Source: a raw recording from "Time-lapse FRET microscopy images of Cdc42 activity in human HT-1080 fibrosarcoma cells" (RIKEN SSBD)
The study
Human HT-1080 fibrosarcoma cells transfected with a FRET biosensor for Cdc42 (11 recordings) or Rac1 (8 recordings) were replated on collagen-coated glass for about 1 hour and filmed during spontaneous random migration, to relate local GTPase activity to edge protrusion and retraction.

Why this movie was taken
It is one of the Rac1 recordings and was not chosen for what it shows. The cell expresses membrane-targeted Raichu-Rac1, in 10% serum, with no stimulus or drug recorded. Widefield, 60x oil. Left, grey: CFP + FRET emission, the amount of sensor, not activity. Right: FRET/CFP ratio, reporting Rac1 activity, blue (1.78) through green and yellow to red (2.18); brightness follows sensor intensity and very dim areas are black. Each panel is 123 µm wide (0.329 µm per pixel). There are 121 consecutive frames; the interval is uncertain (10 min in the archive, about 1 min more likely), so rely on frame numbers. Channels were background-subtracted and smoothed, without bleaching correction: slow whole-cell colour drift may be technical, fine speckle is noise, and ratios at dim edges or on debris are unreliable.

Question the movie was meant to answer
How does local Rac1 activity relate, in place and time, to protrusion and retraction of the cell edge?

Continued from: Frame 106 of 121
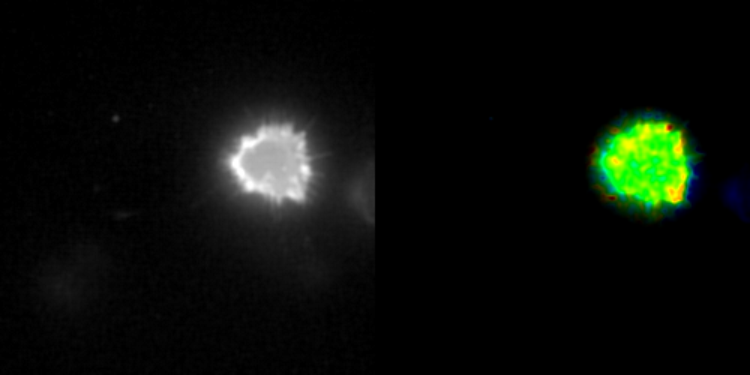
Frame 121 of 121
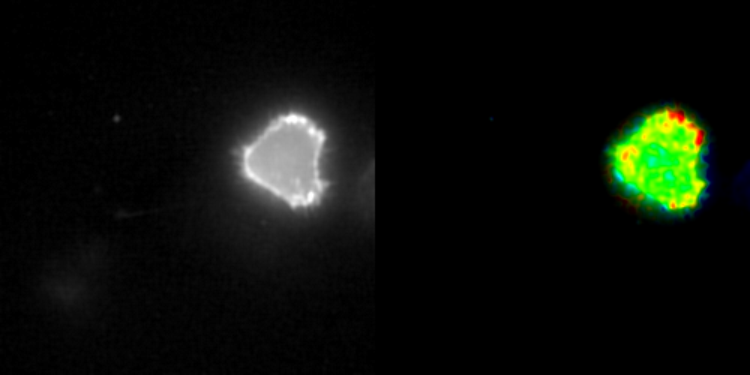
The cell recovers from its contraction and begins to polarise again, which argues against mitotic rounding or lasting light damage. It is most compact around frames 109–112. The corner still active at frame 106 weakens by frame 109, and the opposite end of the same margin takes over with a strong Rac1 hotspot at frame 110, when that corner is at its most withdrawn, spreading along the margin by frame 113. It extends by less than 1 µm to frame 113 and about 7 µm by frame 121, so here Rac1 seems to lead protrusion, unlike the earlier lobes where it rose with or after it.

The old corner is never fully silent. It flares again, most strongly in frame 115, extends about 4 µm over frames 113–120, then weakens. The margin between the two corners bows inward as its band breaks up. The opposite edge gains moderate, patchy activity but withdraws about 3 µm over frames 118–121, so modest Rac1 there did not hold it.

Spread area recovers by about a third. Overall, high Rac1 favours protrusion, while adhesion and contraction probably decide whether it lasts.

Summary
This HT-1080 cell migrates by growing several Rac1-rich lobes and then giving most of them up. From other work, active Rac1 drives WAVE- and Arp2/3-dependent lamellipodia (PMC3817791), while contraction and adhesion turnover withdraw the losing ends; this movie shows Rac1 activity but not actin, myosin or adhesions. The cell first recoils its tail (frame 3), then reverses polarity as its old front dims from frame 11 and collapses by frame 15. The front keeps relocating, turning by frames 24, 29, 38 and 44. A tail becomes the front again over frames 45–49. Opposed active ends stretch the body over frames 51–59 and 73–77, and each contest ends when one lobe dims and recoils (frames 62–63 and 78–79). After frame 91 polarity fades; the cell contracts until about frame 109, then re-extends from an active corner by frame 121. Despite the reversals, the cell ends roughly 50 µm from its starting position, on the neighbour's side. The neighbour meanwhile loses about half its spread area by frame 37 and rounds up, so contact may affect both cells, but the movie does not show whether it does.

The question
Largely answered for place, partly for time. In place, 91% of advancing edge (over 1 µm per frame) has Rac1 above the cell's median, against 24% of edge about to recoil more than 5 µm. In time, local Rac1 matches edge movement best when the edge has just moved, so on average it accompanies or trails motion by up to about one frame; two of three other Rac1 cells behave alike, and the third shows a weaker link with no clear lag. Before recoils, Rac1 declines over about four frames (examples: 11–15, 27–29, 60–63, 77–79). Rac1 gain usually accompanies or follows early outgrowth (21–24, 45–49), but leads it in frames 110–121. In other cells Rac1 rises 20–30 s before protrusion (PMC8942371), a lead this sampling could miss. Exceptions show that Rac1 does not set edge motion alone: an active spike recoiled (frame 34), and an active corner barely advanced (85–89). Cause, and lags in minutes, remain open, because Rac1 was not manipulated, the interval is uncertain, dim or moving edges distort ratios, and the whole-cell ratio rises after frame 71, perhaps technically.

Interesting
1. Losing lobes often stay extended after Rac1 falls, then recoil about 9–24 µm within one or two frames. In drug-driven fibroblast cycles, edge Rac1 instead stays on while the edge stalls and switches off as it retracts (PMC4766498). Adhesions may store contractile tension here until they fail together. The sequence is well supported, the mechanism is not. Image paxillin and myosin II with the sensor, and inhibit ROCK: slower recoil would support it.

2. Opposed active lobes coexist before one wins, and a new front can start while the old one is active (frames 45, 66). Competition may act through tension, which limits secondary fronts in neutrophils (PMC4900667), or shared activators, rather than requiring prior shutdown. Coexistence is clear, the coupling is speculative. Photoactivate Rac1 at one end while measuring membrane tension and Rac1 at the other.

3. The withdrawing cell leaves sensor-bearing remnants on its retraction fibres: one from the frame 50 tail stays put until about frame 72 and is then apparently reeled in by frame 78, while another, left by the frame 29 collapse, stays put to frame 121. These could be torn membrane or migrasomes, which form as swellings of retraction fibres (PMC9950420). Confidence is moderate that they are cell-derived, low on identity. Test with tetraspanin-4 labelling and electron microscopy.

